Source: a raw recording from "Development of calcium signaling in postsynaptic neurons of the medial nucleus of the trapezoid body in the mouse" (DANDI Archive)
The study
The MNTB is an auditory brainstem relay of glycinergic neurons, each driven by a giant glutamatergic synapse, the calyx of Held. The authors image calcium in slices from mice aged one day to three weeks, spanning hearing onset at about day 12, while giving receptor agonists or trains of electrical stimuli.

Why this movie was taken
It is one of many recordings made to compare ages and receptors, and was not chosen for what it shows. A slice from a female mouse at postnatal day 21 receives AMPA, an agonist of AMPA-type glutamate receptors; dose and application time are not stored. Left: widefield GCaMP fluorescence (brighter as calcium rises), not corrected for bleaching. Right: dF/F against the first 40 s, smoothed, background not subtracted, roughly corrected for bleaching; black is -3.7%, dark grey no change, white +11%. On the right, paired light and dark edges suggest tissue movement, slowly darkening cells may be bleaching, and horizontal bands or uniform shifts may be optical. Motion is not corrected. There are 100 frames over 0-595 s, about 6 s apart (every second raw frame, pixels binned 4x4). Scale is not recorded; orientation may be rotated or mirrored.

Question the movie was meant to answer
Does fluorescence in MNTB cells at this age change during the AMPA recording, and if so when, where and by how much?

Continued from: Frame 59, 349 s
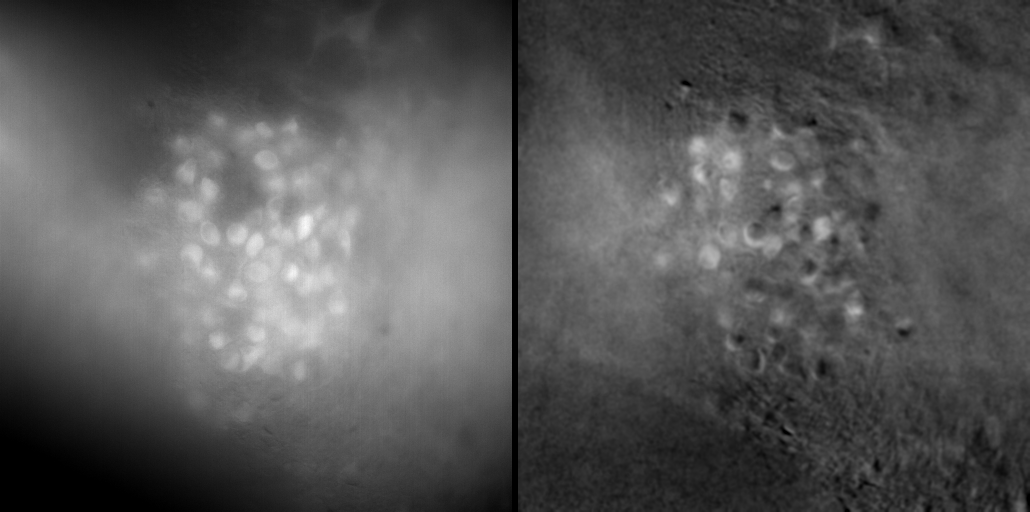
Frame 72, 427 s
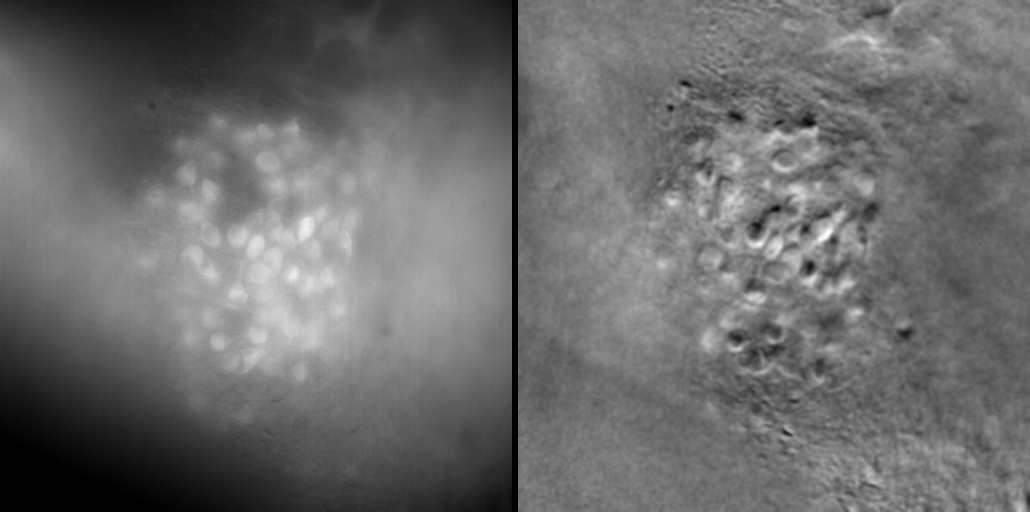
The MNTB neurons recruited by 349 s are clearing their calcium, while a few others take over. Two of the corner somata lose half or more of their contrast by about 385 s, the third fading more slowly, and the bright soma in the edge group opposite the flank declines over the same period, ending as a thin ring. Such staggered recovery fits transients lasting tens of seconds, with extrusion and buffering overtaking entry, rather than calcium overload.

Recruitment moves toward the flank. A soma there fills between 361 and 373 s, one beside the central pair peaks around 385 s, and another on the flank-side edge appears by 403 s and persists, each about 2.5-3% above its surroundings. A soft one near the cluster's end, creeping up since about 373 s, stands out at 415-427 s. AMPA drive or spontaneous activity could explain these.

From 415 s, strong edge relief returns as the nucleus slips sideways, skewing even the central pair into streaks. The nucleus brightens by nearly 3% at the same time, but tissue without visible cells on both sides gains about as much. Much the same sideways slip came with field-wide brightening at 60 s, so this is mostly a focus or light change, not a population calcium response. The margins' swings remain optical.

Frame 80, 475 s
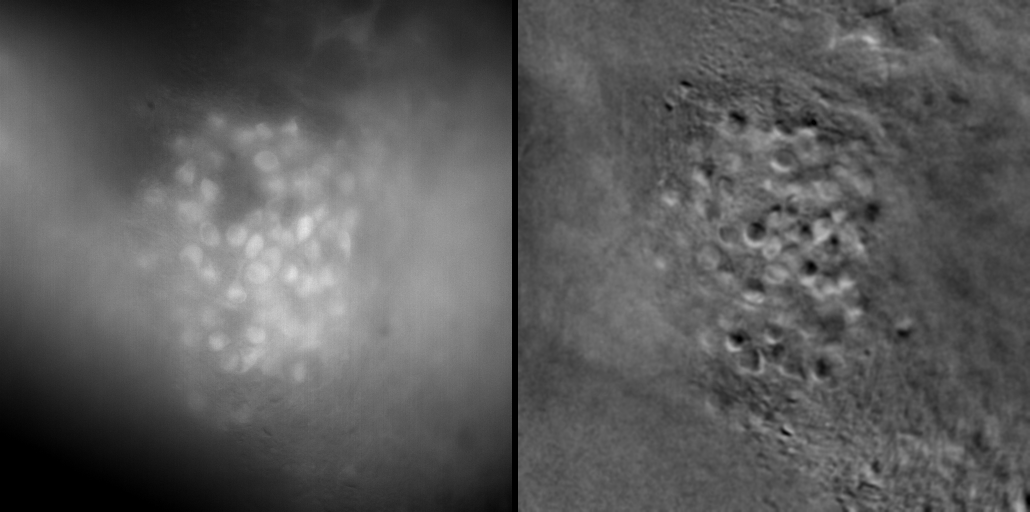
The MNTB neurons show no new wave of calcium here, and activity is waning. The soft soma near the cluster's end that emerged by 427 s peaks at about 439 s, roughly 3% above its surroundings, and then fades steadily to about half that by 475 s. Its decline begins before the slice moves and passes through the movement without a step, so gradual clearance of a transient, as in the earlier cells, fits better than refocusing. The flank-side somata weaken more slowly over the same period, and no other soma fills in.

Between 457 and 469 s edges rearrange across the nucleus, and the central streaks break into rounder profiles as the cells slip back sideways by about a pixel. That suggests a partial mechanical relaxation, rather than AMPA-driven swelling that keeps building. Displacement remains: neighbouring somata near the cluster's end have darker centres and bright rims, which need not mean lower calcium.

Tissue on both sides of the nucleus loses roughly 1.5-2% by 475 s, cell-free areas included, undoing most of the brightening that came with the earlier slip. This dimming is mostly optical, not population-wide calcium clearance.

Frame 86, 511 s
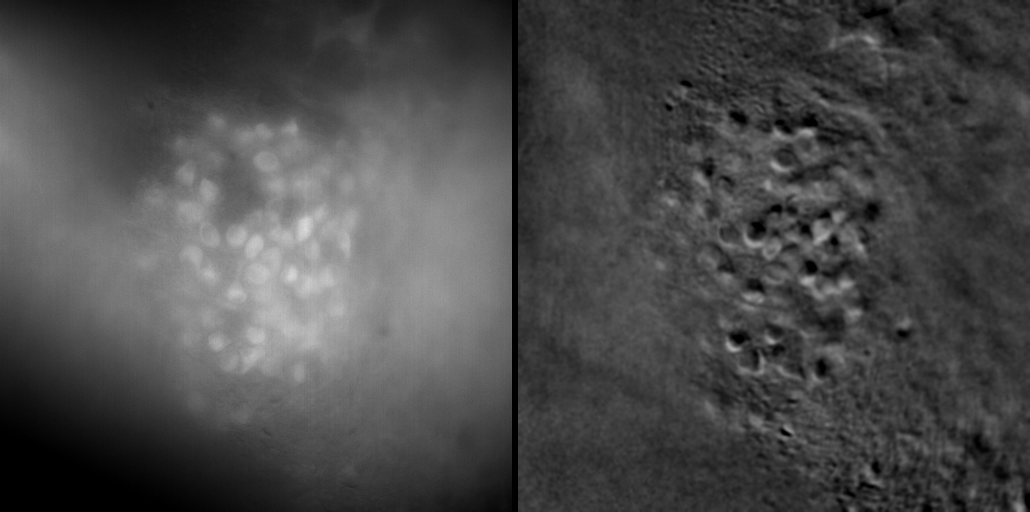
The MNTB neurons show no new calcium transients, and what remains of the earlier activity is subsiding. No soma fills in during these 36 s. The soft soma near the cluster's end sinks further, to about 1% above its surroundings, and a few other softly raised somata and small patches gradually fade. Extrusion and buffering overtaking a weakening calcium entry would fit, as would desensitizing AMPA receptors or drug washout, but bleaching or slow defocus could contribute.

The soma beside the strongest central crescent, which gave the transient at 228 s, is a dark disc. It is no darker against its surroundings than at 475 s, so its calcium is not newly dropping. Its neighbours' darkening centres and fixed bright rims favour bleaching or lasting displacement.

The edge relief eases until about 481 s and then deepens again by about a tenth, as the cells resume a slow drift away from their starting positions. The relaxation was therefore brief, and the tissue or stage is still creeping.

The whole field loses roughly 1-2%, unevenly in time and in cell-free tissue too, so this dimming is mostly optical rather than shared calcium clearance.

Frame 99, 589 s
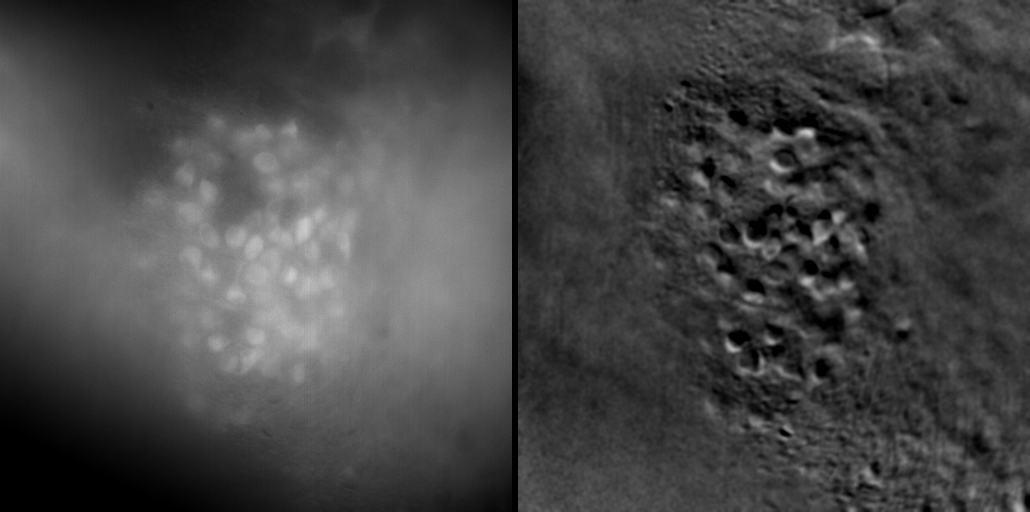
The MNTB neurons end the recording without a new calcium wave. No soma fills in over these 78 s, and the few soft patches beside the nucleus fade a little further. Calcium extrusion outlasting a weakened drive would fit, but so would bleaching or slow defocus.

The change that builds is mostly structural. Dark crescents and discs deepen and widen, and dark gaps spread between somata, while bright rims stay on the same sides. The dark-disc soma keeps the same contrast with its surroundings, so bleaching and displacement explain it better than a private drop in calcium. The cells continue to creep, ending about a fifth of a soma diameter from where they began, and their contrast in the raw fluorescence has fallen by nearly a fifth. Slow swelling or stage drift with defocus, plus bleaching, could do this.

The outer tissue brightens by 535 s, dims, partly recovers at 577 s and dims again, so that is optical. The best evidence for somatic calcium remains the staggered rises of about 3-5% between roughly 210 and 440 s, which reached about a third of the resolvable somata. Without an application time, they cannot be assigned to AMPA from this recording alone.

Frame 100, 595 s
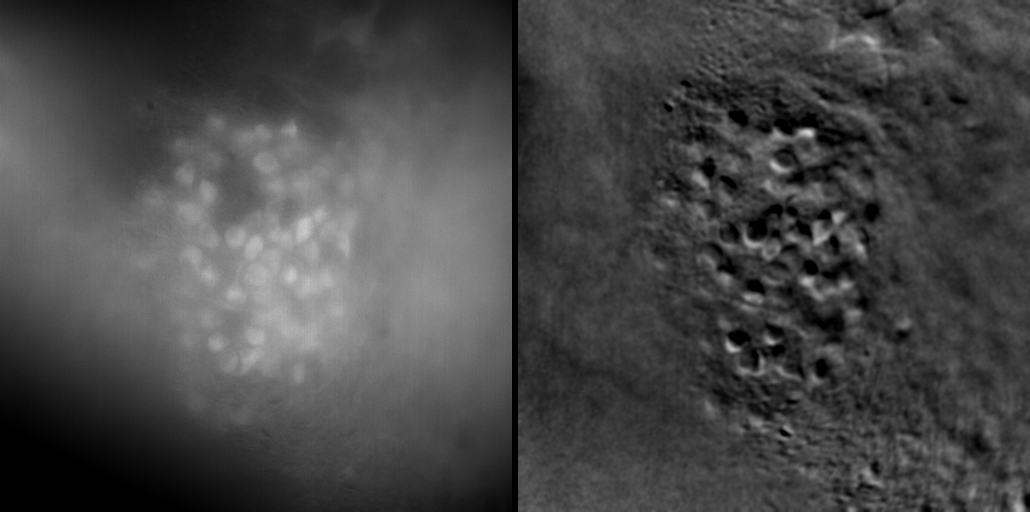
The MNTB neurons do not visibly change in these last 6 s: no soma gains or loses fill, and every dark disc, crescent and bright rim keeps its shape and side. The creep described at 589 s must therefore be too slow to show between neighbouring frames, which fits gradual swelling or stage drift better than a sudden shift. Faint changes in the tissue around the nucleus are no larger than the earlier optical flicker.

The persisting dark discs should not be read as calcium below rest, because bleaching and displacement both leave such marks. The cells still hold clear GCaMP fluorescence with distinct outlines, so there is no sign of widespread lysis or a terminal calcium overload, though this does not establish that they are healthy. The recording thus ends without a shared somatic response, and whether AMPA drove the earlier sparse transients remains open.

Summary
MNTB principal neurons are glycinergic relay cells, normally driven by the calyx of Held through AMPA receptors. Bath AMPA bypasses the calyx; somatic calcium then depends on entry through receptors or voltage-gated channels, any store release, and clearance. In other work, Kv1 channels usually hold these cells to one spike per depolarization (PMC4030206), which would limit calcium entry.

Apart from two somata creeping up by about 1.5%, the nucleus was quiet until about 42 s, when the slice moved; it largely settled by 72 s. Tissue along one flank brightened to about 4-6% at 138-156 s and then weakened, without most somata joining.

From about 210 s, a changing set of somata brightened, typically by 3-5% above their surroundings. One central soma rose to 228 s and faded by 264 s. Others followed at the edge opposite the flank (252-325 s), in the centre (flaring at 319-325 s), at one corner (331-361 s) and on the flank side (343-403 s). The last, near the cluster's end, peaked at about 439 s. In all about a third of some 70 resolvable somata took part, at most about a dozen at once. Transients mostly lasting tens of seconds suggest that calcium entry temporarily outpaced clearance, which then recovered; flank-side cells recovered more slowly.

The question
Yes for individual somata, but there is no clear shared response. The best evidence is the evenly filled central soma, up about 3.5% against its surroundings at 222-228 s, and the staggered rises and falls of about 20-25 somata through about 440 s. True GCaMP changes are probably larger because background was not subtracted. Compare 204, 228, 270, 319 and 349 s.

The large margin swings are mostly optical. The edge relief at 60 s and in the 427 and 595 s frames is mainly displacement, and the field-wide brightening at 54-60 s and 415-457 s came with much the same sideways slip, so it is probably a focus or light change. Late darkening combines defocus and bleaching. Small shared changes could therefore be hidden.

An NMDA recording from the same animal drifted further, yet by the same measure only 2 of 66 somata were raised. Drift alone therefore does not readily produce filled cells. Without an application time or vehicle control, the rises still cannot be assigned to AMPA with certainty.

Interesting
1. Neighbouring neurons brighten at different times and recover over tens of seconds. In an AMPA recording from another P21 mouse, about half the somata rose and most peaked together at 174-198 s; here the peaks spread over more than three minutes. AMPA exposure, excitability or calcium clearance could differ between cells. I am confident of the staggering, but not its cause. Motion-corrected imaging with timed AMPA, vehicle and an AMPA blocker, plus patch recordings, would test this.

2. The central soma that was dim at 0 s and one near the cluster margin both crept upward before the 42 s movement and then stayed raised, the first to the end and the second until after 300 s. They may have had unstable calcium before any drug effect, or drifted in focus. Confidence is low to moderate. A longer baseline, z-stacks and a calcium-insensitive reference fluorophore would help.

3. The flank brightened at 138-156 s while most somata did not. Later, from about 305 s, the nucleus and the tissue opposite the flank gained 1-3% relative to the flank as somata were recruited, an excess mostly lost by about 511 s. Both could reflect calcium in neuropil, deeper neurons or glia. Confidence is low because light, bleaching and focus also changed. Cell-type-specific GCaMP, two-photon imaging, and AMPA with and without tetrodotoxin could identify the source and show whether it needs spiking.

